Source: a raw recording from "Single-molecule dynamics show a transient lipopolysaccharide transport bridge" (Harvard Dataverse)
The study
The authors film single dye-labelled subunits (LptA, B, C, D or E) of the machine that carries LPS from the inner to the outer membrane, in bacteria inferred to be live Escherichia coli, to follow their motion and spot lifetimes.

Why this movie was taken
It is one recording of an arabinose series (labels 0, 1, 5, 15, 30; concentrations unknown) in cells carrying inducible LptC(G153R), a mutant with disrupted LptA binding; this is label 30. Yellow to white: labelled LptC, the inner-membrane-anchored subunit (tag and dye unknown; whether the labelled copy is the mutant is not stated). Blue: cell bodies from one inverted phase-contrast still taken about 30 s earlier, repeated in every frame and possibly offset, so it cannot show change. TIRF lights only the coverslip side of cells. 150 frames, 0.10 s apart, 0-15.2 s, from the start of a 51 s recording; no stimulus recorded. Spot-rich 30.7 µm crop, 0.080 µm per pixel, smoothed, static background subtracted, fixed contrast with saturation, no bleach or drift correction. Spots may vanish by bleaching, blinking or leaving the lit zone; some may be dye on glass. Brightness and counts are not comparable between movies.

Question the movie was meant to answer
How do labelled LptC spots move or stay put, and how long do they remain visible, in cells induced to express LptC(G153R)?

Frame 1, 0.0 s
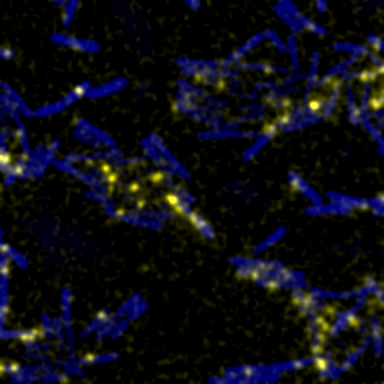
These rod-shaped bacteria, inferred to be *E. coli*, carry the Lpt machine, which keeps the outer membrane supplied with LPS. In other work, LptB2FG uses ATP to pull LPS from the inner membrane and passes it to LptC, whose single helix anchors it there and whose periplasmic domain hands LPS to LptA. LptA links LptC to LptD/E, forming a bridge across the periplasm. An LptC held in a bridge should barely move, because its far end is fixed in the sluggish outer membrane; a free one should diffuse within the inner membrane. G153R weakens the LptA junction, so induced mutant could leave labelled LptC more mobile, either because that copy is itself mutant or because mutant competes for LptB2FG.

At the start, labelled LptC sits in discrete spots of unequal brightness, with fainter, spread signal along some cells. The rod running out from the central cluster is lit along much of its length, but a pinch midway suggests that it is two cells end to end, an inner and an outer one. Many neighbouring rods show little, so labelling, expression or contact with the lit zone probably differs between cells. The brightest spots may hold several molecules, and those in gaps within crowded groups could belong to poorly outlined cells or be dye on glass. One frame cannot separate bridged from diffusing LptC; persistence and displacement will be the test.

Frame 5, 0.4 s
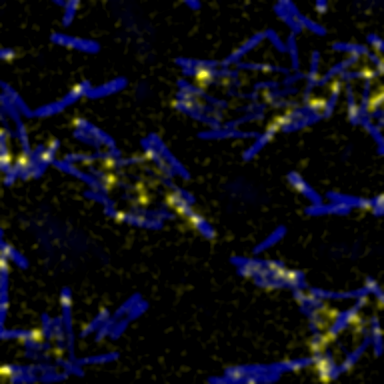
Labelled LptC already behaves as a mixed population: some copies stay nearly in place while others shift, appear or fade within 0.1-0.4 s. The spot near the junction of two end-to-end rods and the one at the lower edge of the central cluster persist with little displacement, as expected for LptC held in a bridge, though 0.4 s is too short to exclude slow diffusion or dye on glass. In the same cluster, two persistent neighbours move a few tenths of a micron apart, which suggests limited motion in the inner membrane.

In the pinched rod running out from the cluster, the inner cell's brightest focus weakens while a second focus in that cell persists, and the outer cell has a focus of its own that peaks at 0.3 s. Mobile LptC molecules overlapping and separating could explain the inner cell's change, but the outer cell's focus probably belongs to a separate membrane. Two bright spots elsewhere in the cluster fade by 0.2 s, while a focus in the upper group brightens by 0.4 s; bleaching, blinking or molecules crossing the lit zone fit as well as unbinding. None of this yet shows that G153R released LptC.

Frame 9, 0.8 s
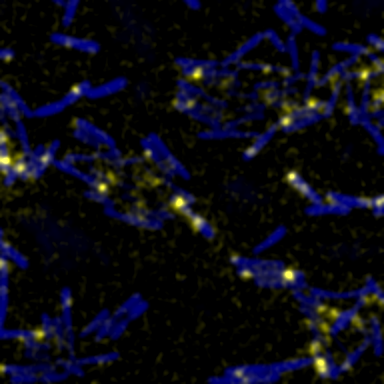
Two spots that looked equally tethered now part ways. LptC at the junction of the two end-to-end rods is still in place, so it remains the best candidate for a bridged copy, although dye on glass would look the same. The spot at the lower edge of the central cluster dims by 0.6 s and is gone by 0.7 s, so its earlier persistence is weak evidence for a bridge. It could have bleached, blinked, or left its bridge and diffused away.

In the same cluster, three LptC foci are bright together at 0.6 s, then the upper disappears and the middle fades, leaving the one that had appeared at 0.5 s. In the pinched rod running out from the cluster, the inner cell's two foci give way to one strong focus between them by 0.8 s, while the outer cell keeps its own focus almost unmoved. In a bent rod elsewhere, signal concentrates at the pole by 0.6 s. Mobile LptC molecules probably meet, overlap and separate within the inner membrane; a lasting assembly is not shown.

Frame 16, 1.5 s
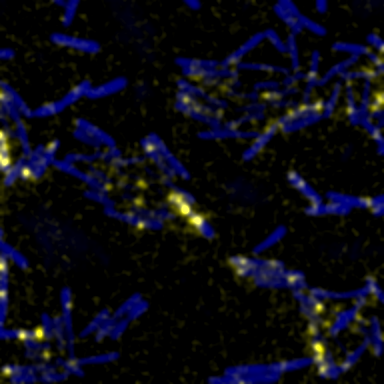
Labelled LptC now shows at least three behaviours: staying fixed, creeping and flickering. In the loose group next to the two side-by-side rods, one spot holds its position from 0.8 to 1.5 s, making it a stronger candidate for bridged LptC, although dye on glass would also stay put. A neighbouring spot fades and returns, which suggests blinking or exchange rather than assembly and disassembly. The earlier candidate at the end-to-end junction dims sharply at 1.1 s and then flickers weakly within about 0.3 µm of its place, as a blinking held copy or successive copies would.

In the inner cell of the pinched rod running out from the cluster, the main focus moves about 0.7 µm toward the pinch between 0.8 and 1.3 s, then stays nearly still while signal reappears behind it by 1.5 s; a second focus brightens in the outer cell. Free LptC probably diffuses until the end of its cell stops it, though unresolved molecules trading brightness could mimic this. In the isolated raft beyond the lone short rod, a persistent LptC focus shifts only slightly as it dims, more like slow diffusion than abrupt release. None of this identifies mutant LptC.

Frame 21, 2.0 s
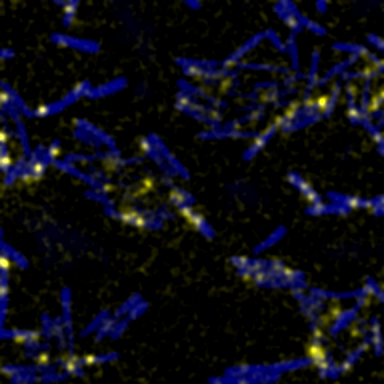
In the loose group beside the two side-by-side rods, labelled LptC shows mobile and near-stationary behaviour side by side. The brightest spot creeps about 0.5 µm in one direction from 1.5 to 1.9 s, then largely vanishes by 2.0 s. That suggests slow movement in the inner membrane, perhaps with LptB2FG but without a firm outer-membrane anchor. A neighbour dims but stays within about 0.3 µm, so it is now the better candidate for bridged LptC there. Two more spots emerge by 1.7 s: one holds its place, while the other wanders and briefly splits in two at 1.9 s, so it probably contains several copies.

In the central cluster, separate foci merge into a streak by 1.9 s, then its middle fades. LptC moving during the exposure, or several molecules lighting up together, could cause this. In the pinched rod running out from it, the inner cell loses its strong foci while the outer cell keeps one, so bleaching, dispersal or departure from the lit zone took only part of the visible LptC. At the outer end of the curved, longer end-to-end cell, a focus brightens almost in place, which need not mean new binding.

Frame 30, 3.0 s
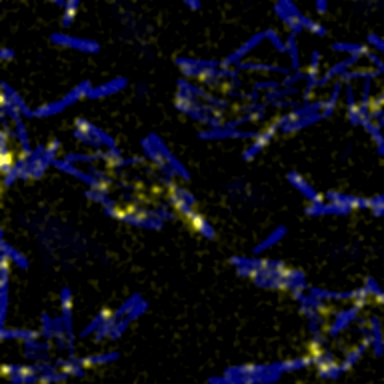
Several labelled LptC copies now stay nearly in place or creep until their signal disappears, which sets slow motion apart from short visible lifetime. At one end of the paired rods above the central cluster, a focus shifts only about 0.3 µm from 2.0 s and is gone by 2.8 s with no visible track leading away. It had already drifted toward that end by about half a micron between 1.5 and 2.0 s, so it looks more like slow inner-membrane diffusion reaching the pole than a firm bridge. At the end-to-end junction, LptC lights up strongly again at 2.2 s, close to where it had flickered, stays within about 0.4 µm and fades at 2.9 s; a held copy that blinks, or a new copy at the same place, would do this. The focus at the outer end of the longer cell fades in place by 2.7 s, so its earlier brightening did not mark lasting binding.

In the outer cell of the pinched rod running out from the cluster, a focus stays bright and within about 0.1 µm from 2.2 to 3.0 s, making it the strongest bridge candidate here; overlapping copies could prolong it. Along the central cluster's lower edge, foci keep regrouping every few tenths of a second, probably as mobile LptC mixes with blinking or newly visible copies. Some LptC remains confined, but whether it is mutant is unknown.

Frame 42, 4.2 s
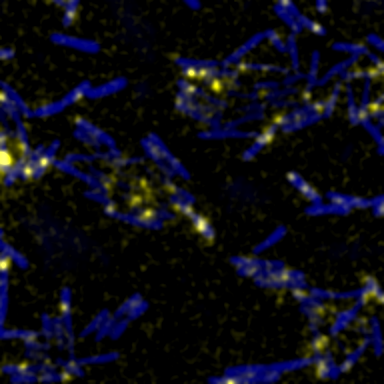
The strongest bridge candidate now looks less secure. In the outer cell of the pinched rod running out from the cluster, LptC stays put until 3.7 s, then the bright centre shifts about 0.4 µm toward the pole by 3.8 s, dims, and recovers by 4.2 s. A second focus brightens in the inner cell, nearly 2 µm away across the pinch, and spreads into a streak before fading. It probably lies in another membrane, so it says little about the held focus; overlap within the outer cell could still have steadied that one.

In the rod at the lower border of the upper group, an LptC focus flickers in place until about 3.5 s, then creeps roughly 0.7 µm along the cell by 4.0 s and ends brighter. Such slow travel fits inner-membrane diffusion, perhaps in complex with LptB2FG, better than a firm bridge; the brightening may be a second copy. At the end of the paired rods on the central cluster's raft side, a focus barely shifts through 3.5 s, is lost at 3.6 s and is back by 3.8 s, more like blinking than release. In the two side-by-side rods, another focus moves almost 0.9 µm from 3.0 to 3.4 s and is gone by 3.6 s, a clearly mobile copy.

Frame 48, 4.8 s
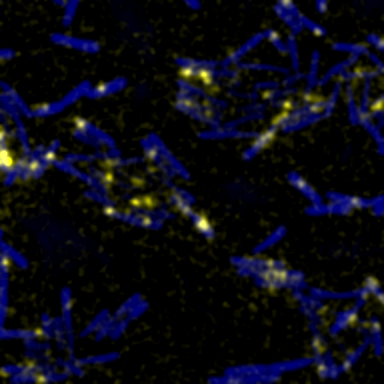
Labelled LptC in the outer cell of the pinched rod is again confined: its focus dims at 4.3-4.4 s, then regains brightness from 4.5 s and stays within about 0.2 µm of where it was. Blinking of held LptC would explain this simply, although a second copy could have reached the same site. The return partly restores this site as a bridge candidate but does not prove one molecule stayed there.

Two LptC foci at the end of the upper group's top rod likewise hold their places from 4.3 to 4.8 s. A bright neighbour stays put, fades at 4.4 s and leaves only weak, extended signal by 4.6 s, as expected from bleaching or from release followed by rapid diffusion.

At that group's lower border, two LptC foci nearly 2 µm apart trade brightness until 4.6 s, then spread into a streak. One lies within the border rod and the other where that rod's end touches the next pair, so they may not share a membrane. The streak runs on past the rod's end, so it probably adds signal from mobile LptC in adjoining cells.

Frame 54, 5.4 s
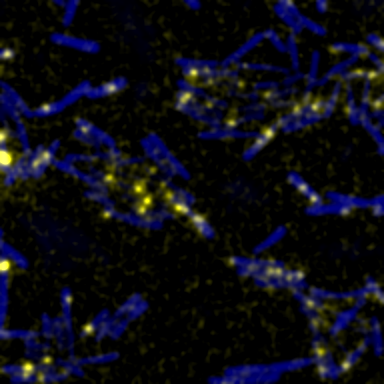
Labelled LptC shows its clearest gradual travel so far in the shorter of two cells lying end to end. One focus moves roughly 0.8 µm along the rod from 4.8 to 5.4 s, mostly toward the outer pole and without a large jump. This is what LptC diffusing in the inner membrane would do, and it argues against a firm bridge to the outer membrane, although exchange between unresolved copies remains possible.

In the outer cell of the pinched rod, the confined focus holds its place through 5.1 s, then fades into weak, extended signal by 5.4 s. Foci light up in the inner cell from 5.0 s. They are unlikely to be released LptC, because they appear while the confined focus is still bright and on the other side of the pinch. In the paired rods above the central cluster, two foci about 1 µm apart stay nearly fixed from 5.0 to 5.3 s, then both largely vanish. Apparent confinement here can last only a few tenths of a second, and bleaching, blinking and unbinding could each end it.

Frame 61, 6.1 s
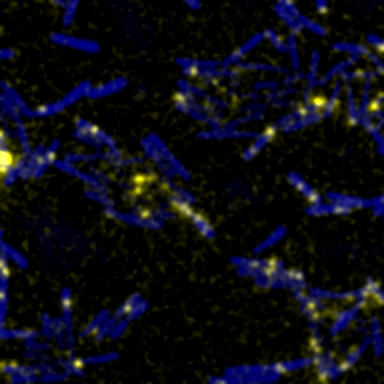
Labelled LptC again splits into held and creeping copies, this time within a micron of each other. In the central cluster, one focus of the lower pair stays within about 0.2 µm from 5.4 to 5.9 s, while its neighbour creeps roughly 0.7 µm along a steady course. Both have faded by 6.0 s, and signal returns near the creeping one at 6.1 s. An upper site persists throughout, although crowding and unclear cell outlines leave blinking, overlap or dye on glass possible.

In the shorter end-to-end cell, the LptC focus that had travelled outward turns back at about 5.5 s and moves steadily inward by roughly 0.7 µm, brightening at 5.8-5.9 s before it disappears by 6.1 s. This reversal favours undirected diffusion in the inner membrane. The longer partner's focus drifts only about 0.3 µm and survives, so it could be bridged or merely slow.

In the paired rods on the cluster's raft side, two foci about 1 µm apart light up by 6.0 s, then the inner one becomes the brighter, as blinking or arriving copies would produce.

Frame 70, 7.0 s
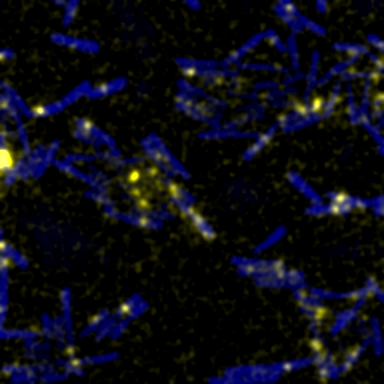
Labelled LptC now shows held and mobile phases within the same cell. In the shorter end-to-end cell, where a focus had travelled and disappeared, LptC reappears by 6.3 s and stays within about 0.2 µm through 7.0 s. A mobile copy may have been captured into a bridge, but another copy becoming visible would look the same. The longer partner's focus also barely moves throughout, which strengthens the bridged reading over slow diffusion.

In the paired rods on the cluster's raft side, two LptC foci about 0.9 µm apart at 6.3-6.4 s give way to one brighter focus between them at 6.5 s, which dims by 6.7 s and remains. Mobile copies probably met and one bleached, blinked or left; lasting assembly is unsupported. In the pinched rod running out from the central cluster, the inner cell dims from 6.5 s while the outer cell gains signal toward its far pole by 6.9 s. These are probably different copies becoming visible in two cells rather than LptC crossing from one to the other.

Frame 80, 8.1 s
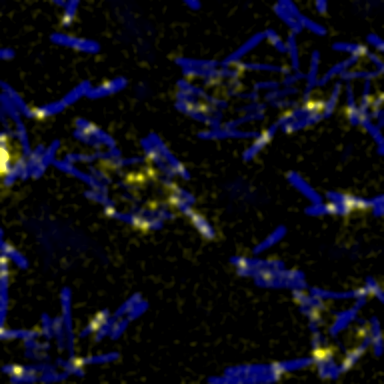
Labelled LptC in the longer end-to-end cell remains confined: its focus persists from 7.0 to 8.1 s, shifting by at most about 0.3 µm. It brightens at 7.8-7.9 s and dims again, so a second copy may have overlapped it. Confinement still suits a bridge, but the earlier long residence may not belong to one molecule.

In the central cluster, the lower LptC focus brightens in place at 7.2-7.3 s, weakens at 7.5 s and is largely gone by 7.8 s. The upper site stays occupied but appears as two foci about 0.7 µm apart by 8.1 s, as if overlapping copies separated or a neighbour became visible. Along the lower-edge rod, a new focus is visible by 7.8 s and creeps about 0.4 µm by 8.1 s, suggesting slow inner-membrane diffusion.

In the lower group of parallel rods, one LptC focus holds its place to 7.5 s, then vanishes by 7.8 s; bleaching, blinking and release followed by fast diffusion all remain possible.

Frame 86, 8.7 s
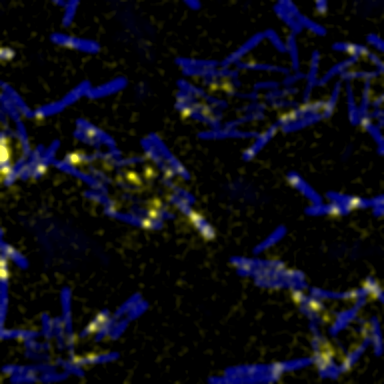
Labelled LptC shows a transition resembling release where the lower parallel rods meet. One very bright focus, gathered from spread signal at 8.0 s, stays put until 8.4 s, dims from 8.5 s and gives way to signal spread over roughly 2 µm by 8.7 s. The group's total signal falls only by about a third as the focus disperses, back to about its level before the focus formed. Several mobile copies coming together and separating fit this better than one bridge letting go, though bleaching contributes.

In the central cluster, the two upper foci collapse to one by 8.3 s at roughly the inner focus's position, and that one stays within about 0.2 µm. The earlier split therefore more likely reflected a briefly visible neighbour than a lasting separation. On the lower-edge rod, the focus that had crept fades by 8.3 s; signal nearer the rod's other end, almost 3 µm away, also drops out and returns at 8.4 s, so it is a different copy.

At the cluster's end nearest the small raft, LptC brightens almost in place from 8.5 to 8.7 s, through capture or blinking. A focus appearing in the raft at 8.4 s instead creeps about half a micron.

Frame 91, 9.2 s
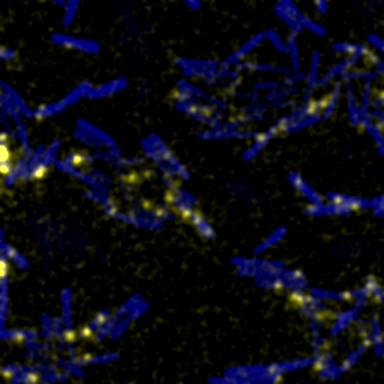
Labelled LptC at the cluster's end nearest the small raft now looks held rather than merely flickering: its focus stays bright and within roughly 0.3-0.5 µm from 8.7 to 9.2 s, making bridging or a confined inner-membrane complex plausible. The raft focus that had crept also stops travelling far and brightens by 9.1 s, through capture or a second overlapping copy.

The long-occupied upper central site weakens instead. Its bright focus dims after 8.8 s, leaving two comparable foci at 9.0 s and then diffuse, weaker signal. Several copies probably shared or replaced one another there, so its long occupancy overstates how long any one LptC stayed. On the lower-edge rod, a focus creeps about 0.5 µm by 8.9 s and is gone by 9.0 s, more like membrane diffusion than a bridge.

In the loose group beside the two side-by-side rods, overlapping foci separate to about 1.6 µm while a third stays nearly fixed from 8.8 s. Held and mobile LptC still coexist, with no sign of which copies are mutant.

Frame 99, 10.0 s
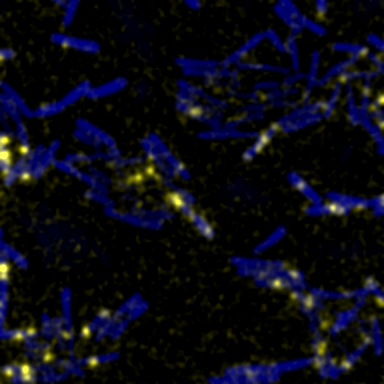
Labelled LptC at the cluster's end nearest the small raft loses its held appearance: its focus is still in place at 9.4 s, then only weak signal remains nearby from 9.5 s and is gone by 10.0 s. Bleaching, or release with faster diffusion, fits. The raft's bright focus lengthens at 9.3-9.4 s and weakens at 9.5 s, leaving it beside another focus about 1.2 µm away that was already visible at 9.4 s. It probably contained several mobile copies; the capture suggested earlier was not lasting.

The upper central site brightens again and stays within about 0.3 µm through 9.7 s, so its earlier dimming was not final loss. A neighbour about 1 µm away also holds nearly still. Blinking or replacement could prolong both beyond one binding event.

On the lower-edge rod, LptC now stays put from 9.4 to 9.7 s before fading, unlike the earlier creep there. In the inner cell of the pinched rod running out from the cluster, signal concentrates into a focus by 9.7 s that persists, through pausing or overlap.

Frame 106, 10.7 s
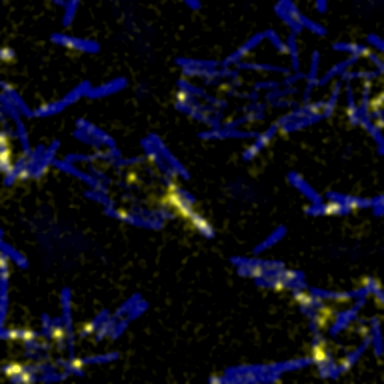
Labelled LptC in the pinched rod running out from the central cluster no longer looks paused. The inner cell's bright focus loses strength at 10.1 s, and by 10.4-10.7 s signal forms a streak several microns long across both cells. Total signal in the two cells rises by about two-thirds as the streak forms, so newly visible copies must have joined. Several LptC copies diffusing in each inner membrane and overlapping explain this better than one molecule spreading out.

Where the lower group meets its parallel rods, LptC at their near end flickers but keeps returning within about 0.3 µm, as a held, blinking copy would. Its neighbour at the base of the upright rod brightens by 10.5 s and shifts roughly 0.7 µm by 10.7 s, so it is probably mobile.

The upper central site dims and spreads, then is compact again by 10.7 s, while its neighbour fades. On the lower-edge rod, a focus that appears by 10.6 s hardly moves, but one or two frames are too few to tell capture from slow diffusion.

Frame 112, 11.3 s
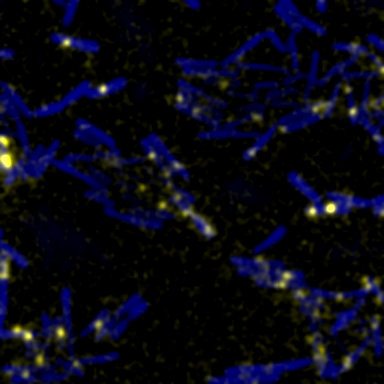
Labelled LptC in the shorter end-to-end cell becomes visible by 10.9 s and then stays within about 0.2 µm, while in the small group where three rods meet, one bright focus barely moves throughout and a second appears nearby by 11.0 s and also holds its place. Bridged LptC would behave this way, but a few tenths of a second cannot exclude temporary confinement, and the brighter focus could contain several copies.

Where the lower parallel rods meet their group, LptC creeps inward and then shifts by roughly half a micron between 11.2 and 11.3 s. If this is one molecule, it is mobile, so the held, blinking copy proposed at 10.7 s now looks less likely.

In the rod running out from the central cluster, the streak dims progressively, leaving weaker signal that extends to the far pole, as bleaching or dispersal of several diffusing copies would produce. The upper central site's compact focus also fades after 10.8 s, leaving weak signal nearby.

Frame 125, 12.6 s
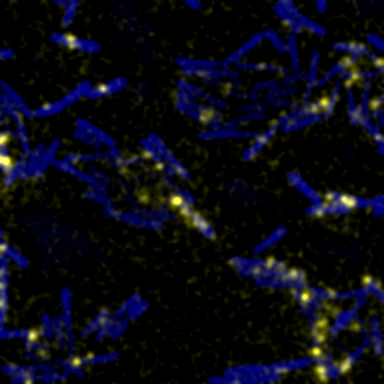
Labelled LptC where three rods meet goes from looking held to redistributing. Two foci keep their places through about 12.1 s, well over a second for the brighter one apart from a sharp one-frame dim at 11.6 s; then that one weakens from 12.2 s, its neighbour dims by 12.4 s, and several foci appear across the adjoining rods, the strongest about 1.3 µm away by 12.6 s. The group's total signal is as high at 12.6 s as before the foci broke up, so movement of visible copies fits somewhat better than bleaching. Replacement by other copies cannot be excluded, since a third focus was already nearby at 11.5 s.

In the shorter end-to-end cell, LptC dims and recovers but stays within roughly 0.4 µm, which strengthens the case for a bridge or other confinement over free diffusion.

In the pinched rod running out from the central cluster, signal strengthens again, so its earlier dimming was not lasting loss. A focus at the inner cell's near end recurs nearly in place from 11.5 s beside a changing streak, suggesting that confined and mobile LptC occur together.

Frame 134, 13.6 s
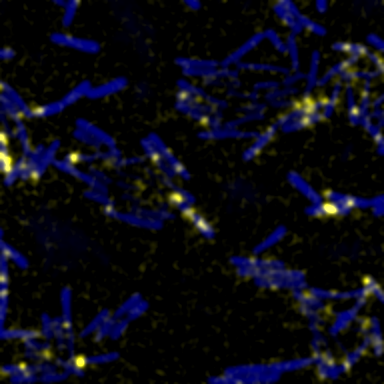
Labelled LptC reappears at the central cluster's end nearest the small raft, where it had seemed lost at 10.0 s: a focus bright by 12.9 s dims by about a third at 13.1 s, then recovers and stays within about 0.4 µm to 13.6 s. A held copy among others that blink would do this, as would new copies reaching the same site, so the earlier loss need not have been permanent release. The wandering of a few tenths of a micron argues against dye fixed to the glass.

Where three rods meet, signal returns by 13.1 s to a focus at the earlier bright spot's position, which holds to within about 0.4 µm. A second focus seen about 1.6 µm away at 13.3 s is lost as the first fills out, so overlap of mobile copies is as likely as capture.

The shorter end-to-end cell's confined LptC fades in place, ending a bridge candidate without showing release. In its longer partner, a focus fades almost completely by 13.0 s and signal returns about 0.7 µm nearer the outer pole; slow inner-membrane diffusion or a different copy becoming visible would look the same.

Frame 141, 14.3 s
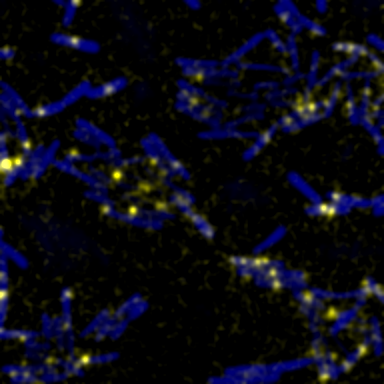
Labelled LptC at the cluster's end nearest the small raft now looks like a held copy that blinks: its focus dims at 13.8 s, is bright again at 14.0-14.1 s and dims again, staying within about 0.3 µm. Replacement copies remain possible.

Where three rods meet, the compact focus instead dims at 13.8 s and separates into two foci, about 0.9 µm apart by 13.9 s and 0.7 µm apart by 14.3 s. Its earlier brightening therefore more likely came from overlapping copies than from one capture.

In the shorter end-to-end cell, LptC reappears at 13.8 s and flickers within about 0.3 µm, so the earlier fade was not the end of visible LptC there. The longer partner's focus stays near the outer pole, through capture or because the pole limits diffusion.

The pinched rod running out from the cluster loses the inner cell's focus by 14.2 s, leaving a weak streak, while inside the cluster a focus visible from about 14.0 s brightens and holds to within about 0.4 µm.

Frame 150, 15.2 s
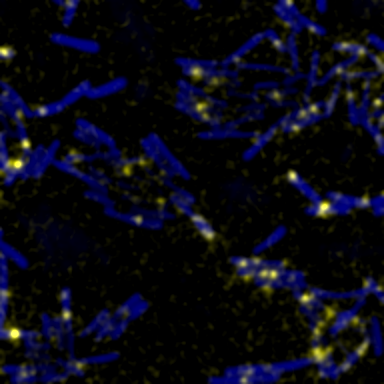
Labelled LptC ends the clip still mixed, and its short stays still cannot be read as bridge lifetimes. In the central cluster, the bright upper focus vanishes by 14.5 s while a site more than 2 µm away sharpens and stays nearly fixed until 14.7 s, then fades. Signal was already there at 14.4 s, so this is probably another copy. A lower focus holds until 14.7 s, then weakens as a second appears about 1 µm away along the edge rod; release or bleaching fits.

Where three rods meet, the separated foci become one bright spot by 14.7 s, supporting repeated overlap over one lasting capture, and a new focus lights the tip of the bent rod there from 14.8 s and holds its place. In the pinched rod running out from the cluster, the inner cell's focus is bright at 14.7 s and fades by 15.0 s, while the outer cell's own signal lingers at its far pole; with the pinch between them, these are probably separate copies.

The longer end-to-end cell's LptC stays within about 0.2 µm near its outer pole, through bridging or polar confinement; its shorter partner's signal is gone by 14.6 s. Whether G153R frees LptC needs comparison across the arabinose series.

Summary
LptC sits in the inner membrane, receives LPS from LptB2FG and passes it to LptA, which continues the bridge to LptD/E. A bridged copy should barely move, while an unbridged one should diffuse in the inner membrane. Labelled LptC showed both behaviours throughout, with no sustained shift from one to the other. Some foci stayed within about 0.1-0.3 µm, as in the outer cell of the pinched rod running out from the cluster (2.2-3.7 s) and the longer end-to-end cell (7.0-8.1 s). Others crept: a focus in the shorter end-to-end cell travelled about 0.8 µm from 4.8 to 5.4 s, then came back by 6.0 s. In the pinched rod, which is probably two cells, LptC formed a long streak at 10.4-10.7 s as more copies became visible. Many stays ended within a second, but several sites lit again, including the upper central site and the cluster's end nearest the small raft. Mean signal fell by only about a fifth, so bleaching had not exhausted the visible pool.

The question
This movie answers partly. Labelled LptC is mixed: some foci hold still, others creep 0.4-0.9 µm within about half a second, and crowded signal merges and splits. The 4.8-6.0 s frames best show motion; 2.2-3.7 s best shows confinement. Visibility ranges from a few tenths of a second to more than 3 s at a few sites, but apparent stays are not bridge lifetimes. Bleaching and blinking can shorten them, while overlap and replacement can lengthen them, as the upper central site showed at 8.8-9.7 s. Two uninduced recordings show the same mixture, so it is not itself a sign of the mutant. In simple linking, about 37% of displacements over 0.4 s were below 0.2 µm in two induced recordings and about 46% in the two uninduced ones. Crowding, spot brightness and dye on glass also differ between them, so this hint does not show that G153R freed LptC. The movie cannot tell mutant from wild-type copies. That requires single-molecule tracking across the arabinose series, with bleaching controls.

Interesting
1. LptC keeps returning near the outer pole of the longer end-to-end cell (1.8-2.7, 5.2-8.7 and 13.3-15.2 s) and at the far pole of the pinched rod's outer cell (6.9, 8.6 and 14.9 s). Poles might retain bridges or simply confine diffusion. The recurrence is fairly clear, its cause uncertain. Mapping positions against a freely diffusing membrane protein would test this.

2. Some sites go dark and light again nearly in place, notably the cluster's end nearest the small raft (8.6-9.4 s, then 12.9-14.3 s). One held copy may blink, or a long-lived LptD/E-LptA partner may recapture LptC. Dye on glass is less likely: a spot lying off the cells in an uninduced recording wandered only about 0.05 µm over 7.6 s, while this site wanders a few tenths of a micron. I favour blinking or replacement, with low confidence. Two-colour imaging with LptD, plus fixed and unlabelled cells, would separate these.

3. The pinched rod running out from the cluster carries signal throughout, while the short isolated rod beyond it shows almost none. Arabinose uptake adds cell-to-cell variation to induction in other work (PMC3711423), but that would matter here only if the labelled copy is the induced one; labelling or contact with the lit zone could differ too. Confidence is high for the difference, low for the cause. Per-cell epifluorescence with an expression reporter would test it.

